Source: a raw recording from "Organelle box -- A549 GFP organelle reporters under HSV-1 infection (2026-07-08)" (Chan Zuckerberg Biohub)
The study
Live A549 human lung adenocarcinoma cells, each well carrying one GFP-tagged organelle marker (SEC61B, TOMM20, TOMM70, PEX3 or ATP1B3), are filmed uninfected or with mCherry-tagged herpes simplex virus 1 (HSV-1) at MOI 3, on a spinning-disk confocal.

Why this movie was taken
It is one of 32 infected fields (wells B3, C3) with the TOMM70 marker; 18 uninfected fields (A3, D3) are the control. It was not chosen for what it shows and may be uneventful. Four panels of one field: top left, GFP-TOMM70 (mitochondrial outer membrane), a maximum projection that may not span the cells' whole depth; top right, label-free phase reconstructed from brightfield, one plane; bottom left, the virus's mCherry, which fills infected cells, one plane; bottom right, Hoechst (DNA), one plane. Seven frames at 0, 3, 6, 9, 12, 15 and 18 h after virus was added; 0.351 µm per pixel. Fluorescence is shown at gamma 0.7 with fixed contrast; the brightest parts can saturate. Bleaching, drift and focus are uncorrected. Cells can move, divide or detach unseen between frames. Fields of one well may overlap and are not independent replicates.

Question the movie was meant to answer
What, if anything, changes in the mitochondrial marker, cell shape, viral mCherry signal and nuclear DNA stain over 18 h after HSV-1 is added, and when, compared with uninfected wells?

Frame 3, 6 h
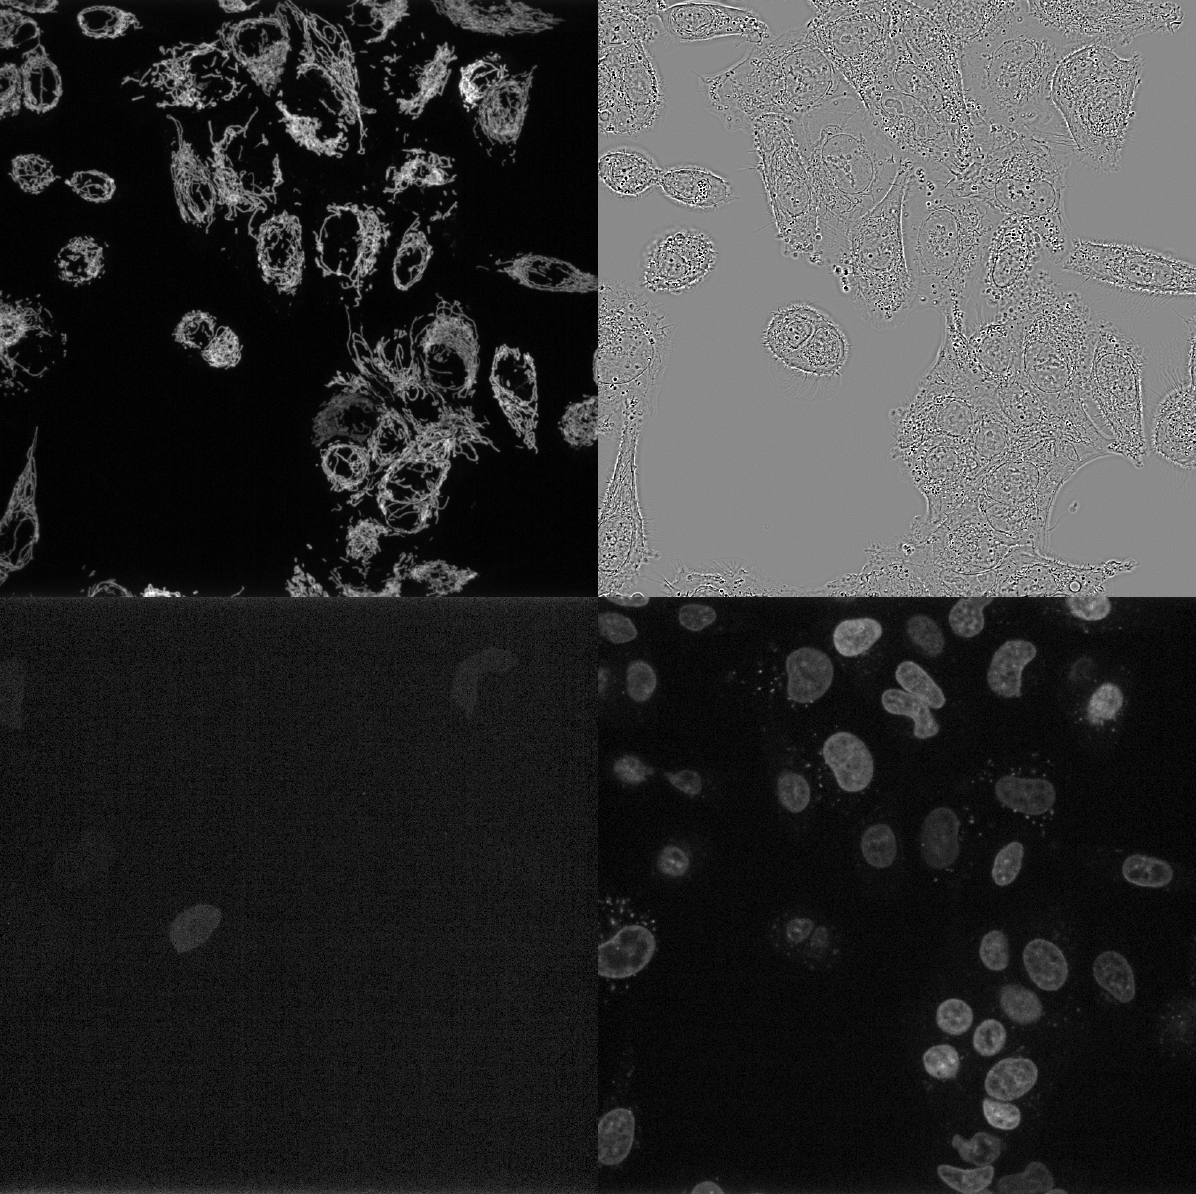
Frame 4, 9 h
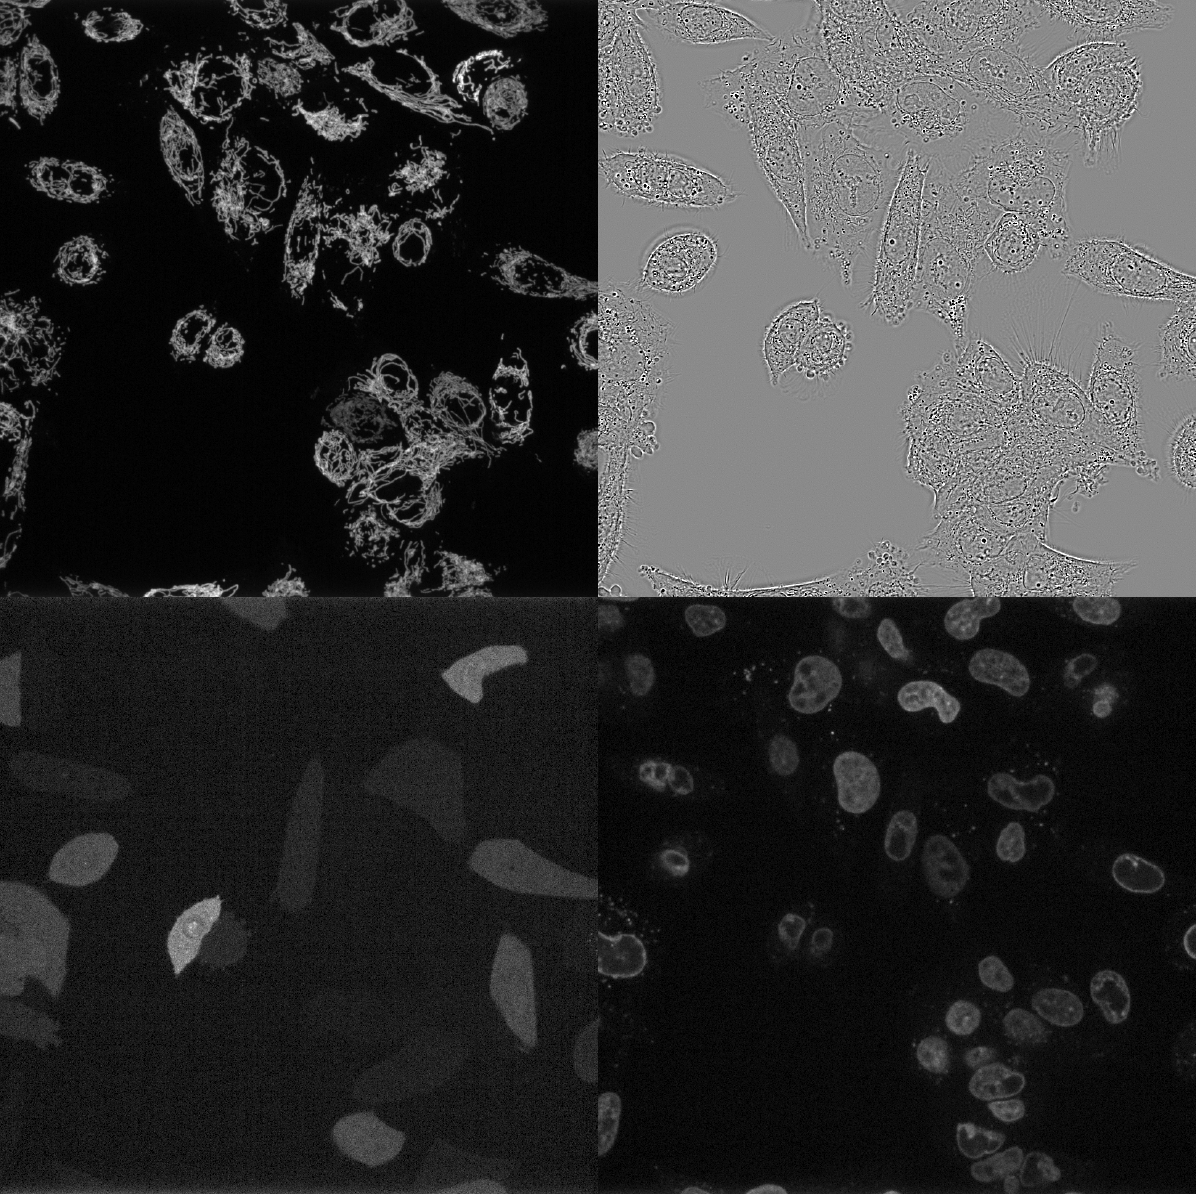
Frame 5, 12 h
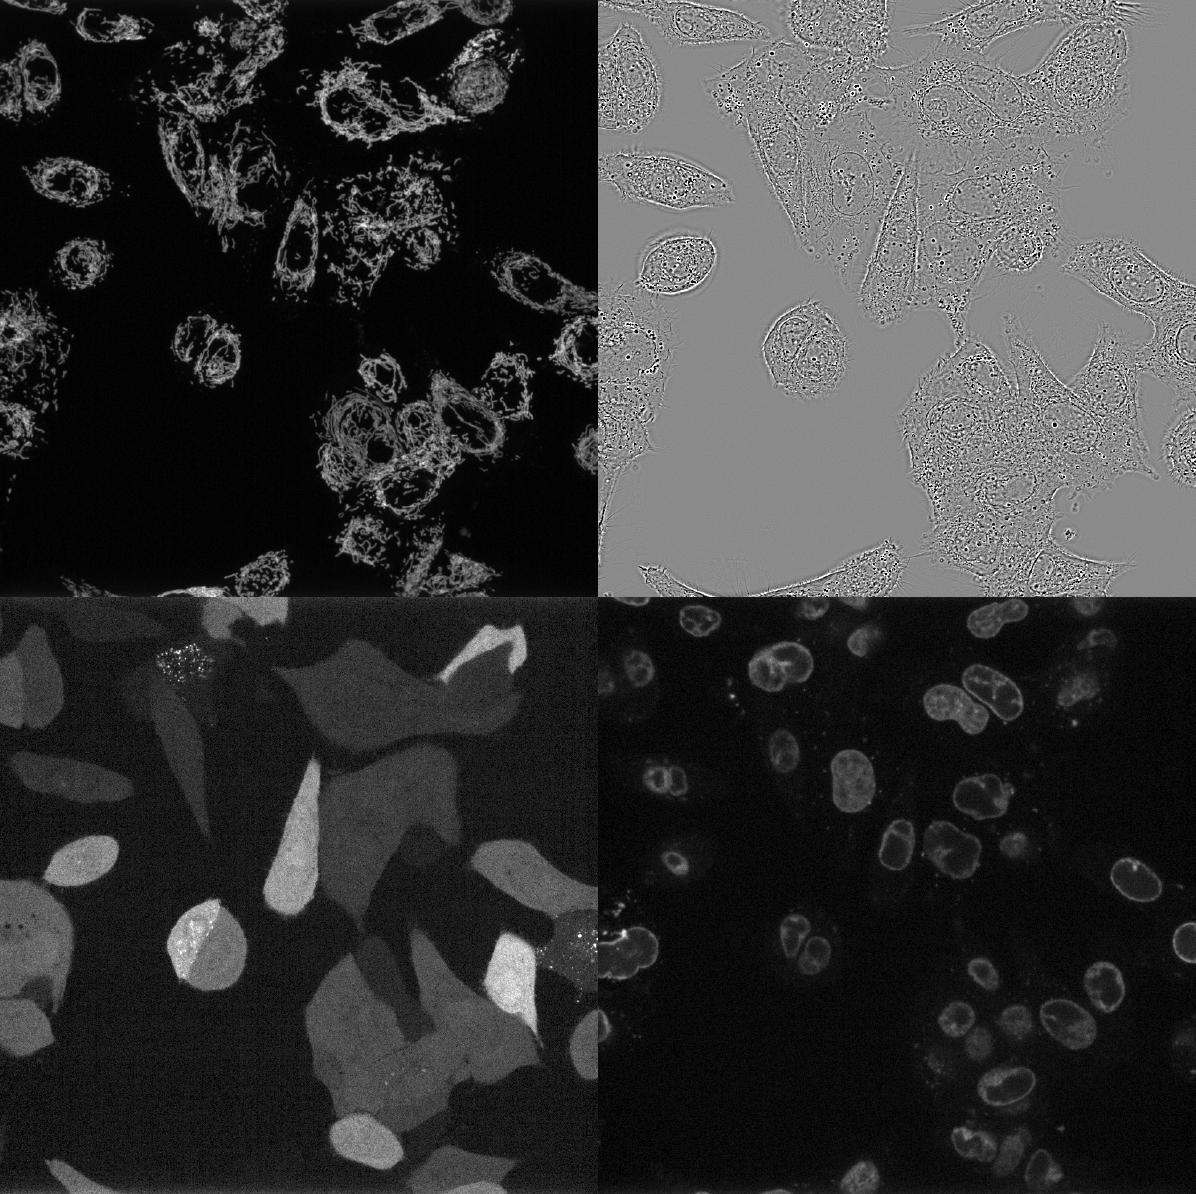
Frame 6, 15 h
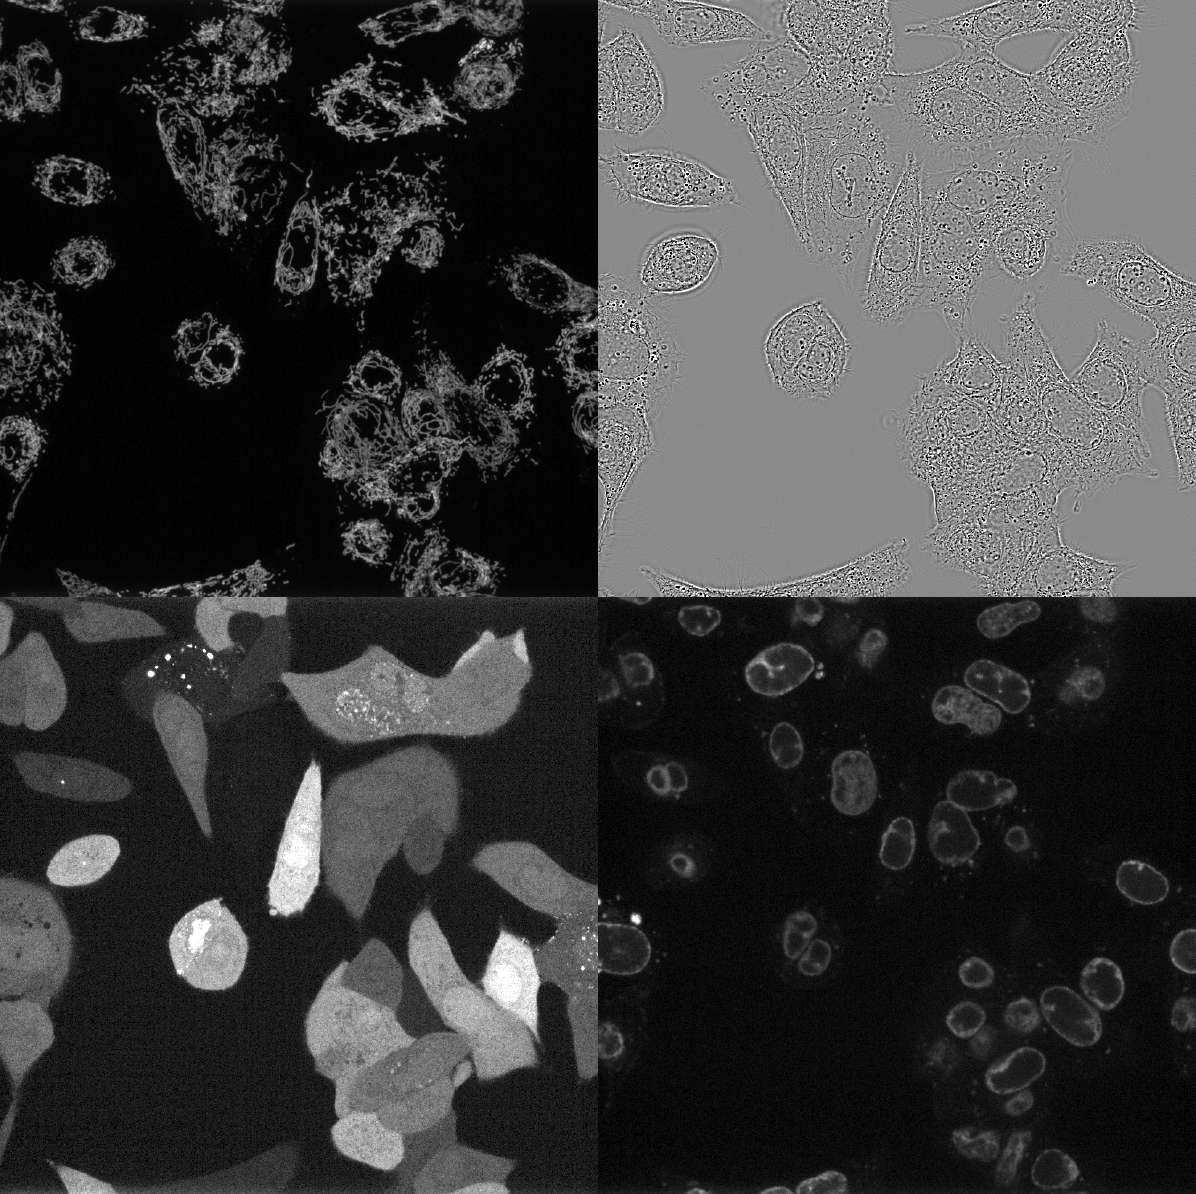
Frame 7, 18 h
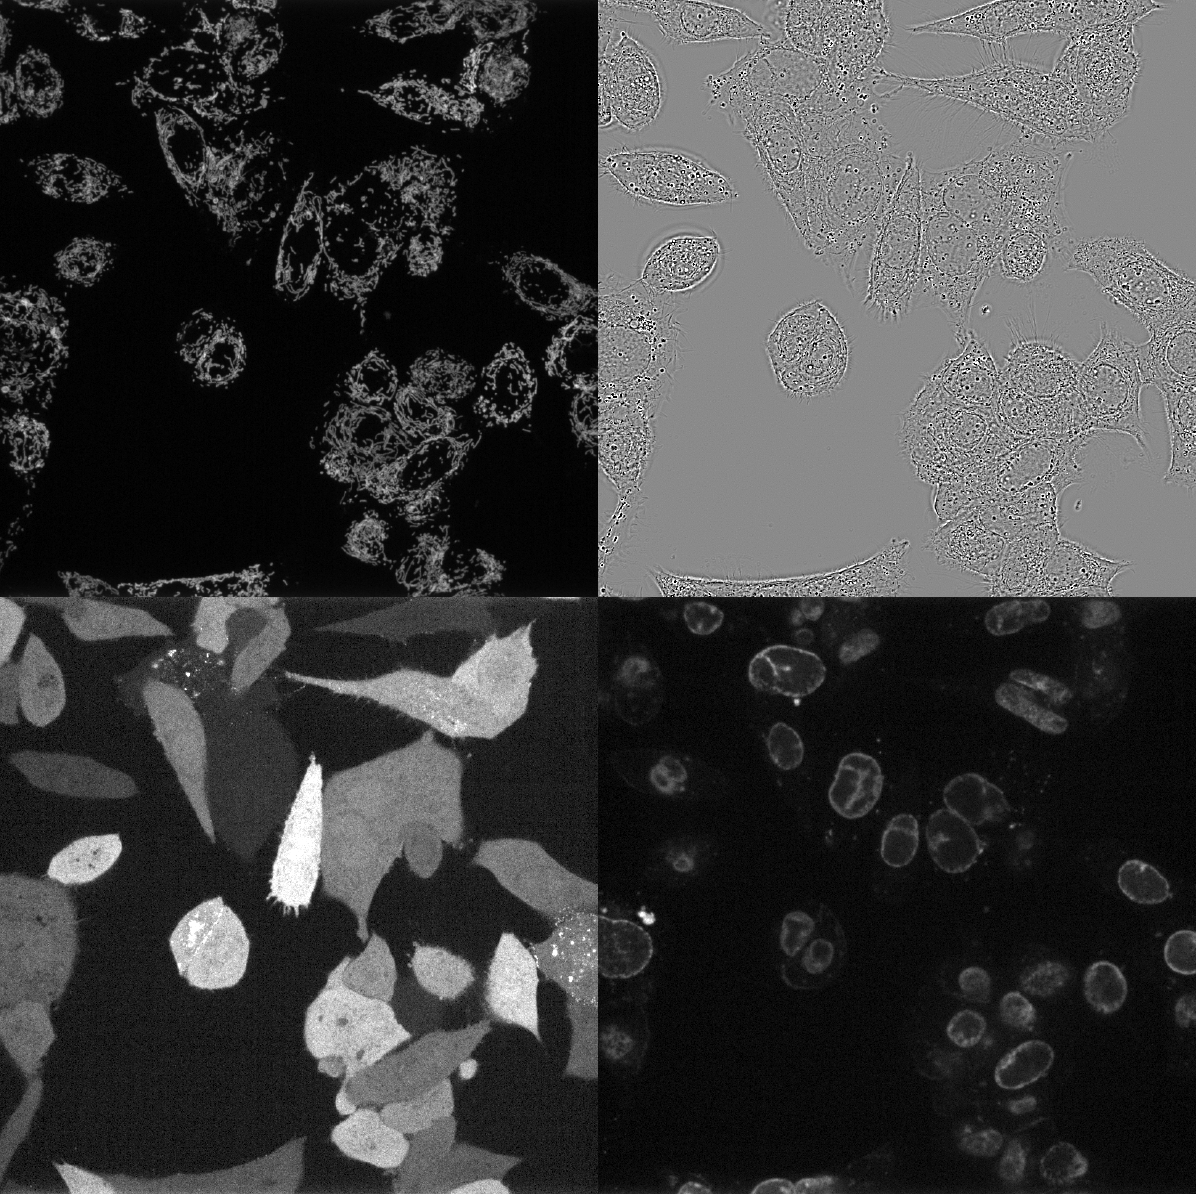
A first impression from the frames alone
Two neighbours lose their mCherry border and keep equal reporter levels, as expected for selective cell-cell fusion. Seen: a sharp mCherry border at 9 h is gone at 12 h. One outline then holds two nuclei, with even signal that stays even as it rises to 18 h. Known: HSV-1 glycoproteins can drive membrane fusion, though many strains form few syncytia. Inference: the cytoplasms joined. The background gives no reason to expect fusion here, and other touching infected cells keep their borders, so something local may decide which pairs fuse.

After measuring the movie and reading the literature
Two infected lung cells fuse into one
Between 9 and 12 hours after herpes virus was added, two touching lung cells, one making the viral red reporter and one not yet, lost the sharp border between them, came to hold the reporter evenly and drew their two nuclei together, as expected if the virus had fused them.

What is untested comes first. There is no membrane marker, bleaching test, fusion-deficient virus or unbiased tally of contacts, so membrane opening and viral cause are inferred, and 'selective' is not established.

Herpes simplex virus carries membrane-fusing glycoproteins, and some strains join infected neighbours into multinucleate syncytia. The reader suspected one such event in the upper island.

The pixels bear the observation out for that one pair. At 9 h one cell contains mCherry and its neighbour almost none, with an abrupt step (log2 1.4-2.7, three profiles). At 12, 15 and 18 h all nine profiles at that place lie between -0.12 and 0.21, while signal rises about 3.5-fold, below saturation. Each cell has one nucleus at 0, 3, 6 and 9 h, so neither was binucleate and neither left. The nuclei are about 38 µm apart at 9 h, then 22, 19 and 17 µm (from centroids). The outline doubles, the mitochondria mingle and phase shows no line between the nuclei. mCherry and Hoechst are single planes; only the GFP is a projection, so the mingling is weak support alone.

Some measurements went the other way. The left pair in this field and a pair in B_3_5 became nearly equal with an internal line still visible, so equal reporter is not proof. A third cell touching the pair also converges, from 1.84 to 0.44 log2, while keeping its border. In the upper-right group reporter was graded at 12 h. The sample of 19 bordered pairs is biased and gives no chance rate.

Two other infected movies each hold one measured event: in B_3_8 a cell negative at 9 h joins an even outline at 12 h with a rosette of about six nuclei, and in C_3_3 a cell negative at 12 h is about even with its neighbour by 15-18 h. That makes 3 events in 3 of 4 infected movies. C_3_3 shares the main well and may overlap. Neither of the 2 controls can show border loss; by eye over seven frames neither forms a new rosette.

HSV-1 fusion is in print, including its dependence on strain and multiplicity and the partner preferences of mutants (PMC5962101; PMC10675736). The record names no strain and has no paper. What is left as new is live pair-by-pair timing in A549. The practical lesson is modest: measurements per cell after 9 h in these wells should allow for fused cells.

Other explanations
1) Unfused cells whose reporter converged (about 6%). For: the main left pair goes nearly even by 18 h with its border line kept, and a B_3_5 pair goes from about 3-fold different to nearly equal with an internal line; so equality alone is not proof, and the third cell here also converges. Against: no line here, evenness at three times, nuclei gather. 19 hand-placed bordered pairs had median |log2| 1.16 at 18 h and 1 below 0.2, but they were chosen for having a visible border and at least one point missed its cell, so this gives no chance rate. 2) Negative cell left and A was binucleate or spread (<2%): both nuclei are tracked, one per cell, from 0 h. 3) Overlap in the one mCherry plane (about 2%): would give a stepped or summed zone, not evenness over the whole outline. 4) Display, projection or gamma (<1%): mCherry and Hoechst are single planes, unsaturated in this pair; only the GFP is a projection, so mitochondrial mingling could partly be overlap and is weak support alone. 5) Transfer by gap junction or thin bridge (<2%): mCherry is too large for gap junctions (established knowledge); bridges would not remove the border.

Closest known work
Nearest: PMC5962101 (opened, passages). Same: HSV-1 syncytia by 12-18 h at MOI 0.5-3, from syncytial mutants or drug-treated wild type; says fusion rarely occurs in HSV-1 infections, rises with MOI in drug-treated wild type, and that gK-type mutants prefer infected and gB-type uninfected partners. Differs: Vero and other cells, fixed or bulk assays, not pairs followed live. PMC10675736 (opened, passages): isolate HB94 strongly fuses cells with gathered nuclei, HN19 little; syncytium assay in Vero at MOI 0.01, fixed at 24 h. PMC13556964 (opened, passages): review of syncytium-forming HSV-1. PMC3698045 (opened, passages): GFP HSV-1 in A549; the passages found report no syncytia. PMC10892784 (not opened; abstract): hyperfusogenic strain ANG. Left as new: only the live, pair-by-pair timing in A549 with this reporter virus, which I did not find in limited searches.

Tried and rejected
Main left pair: looks merged on the shared contrast; its border line persists at 18 h on rescaling and it is partly near saturation, so not counted. B_3_5 pair: not counted, line persists. Main upper group: the reporter at 12 h is graded (88 to 40 along the profile), not even, and becomes more even by 15-18 h; the bright crescent goes from 134 against 40-88 at 12 h to 565 against 503-601 at 18 h. Probable further fusion, but nuclei are not cleanly trackable, so not counted. B_3_8 outline area varied with neighbours and was not used. A log2 map of three infected fields was made to count all contacts and their fates, but borders and cell identities could not be followed reliably over 3 h, so no fusion rate is given.

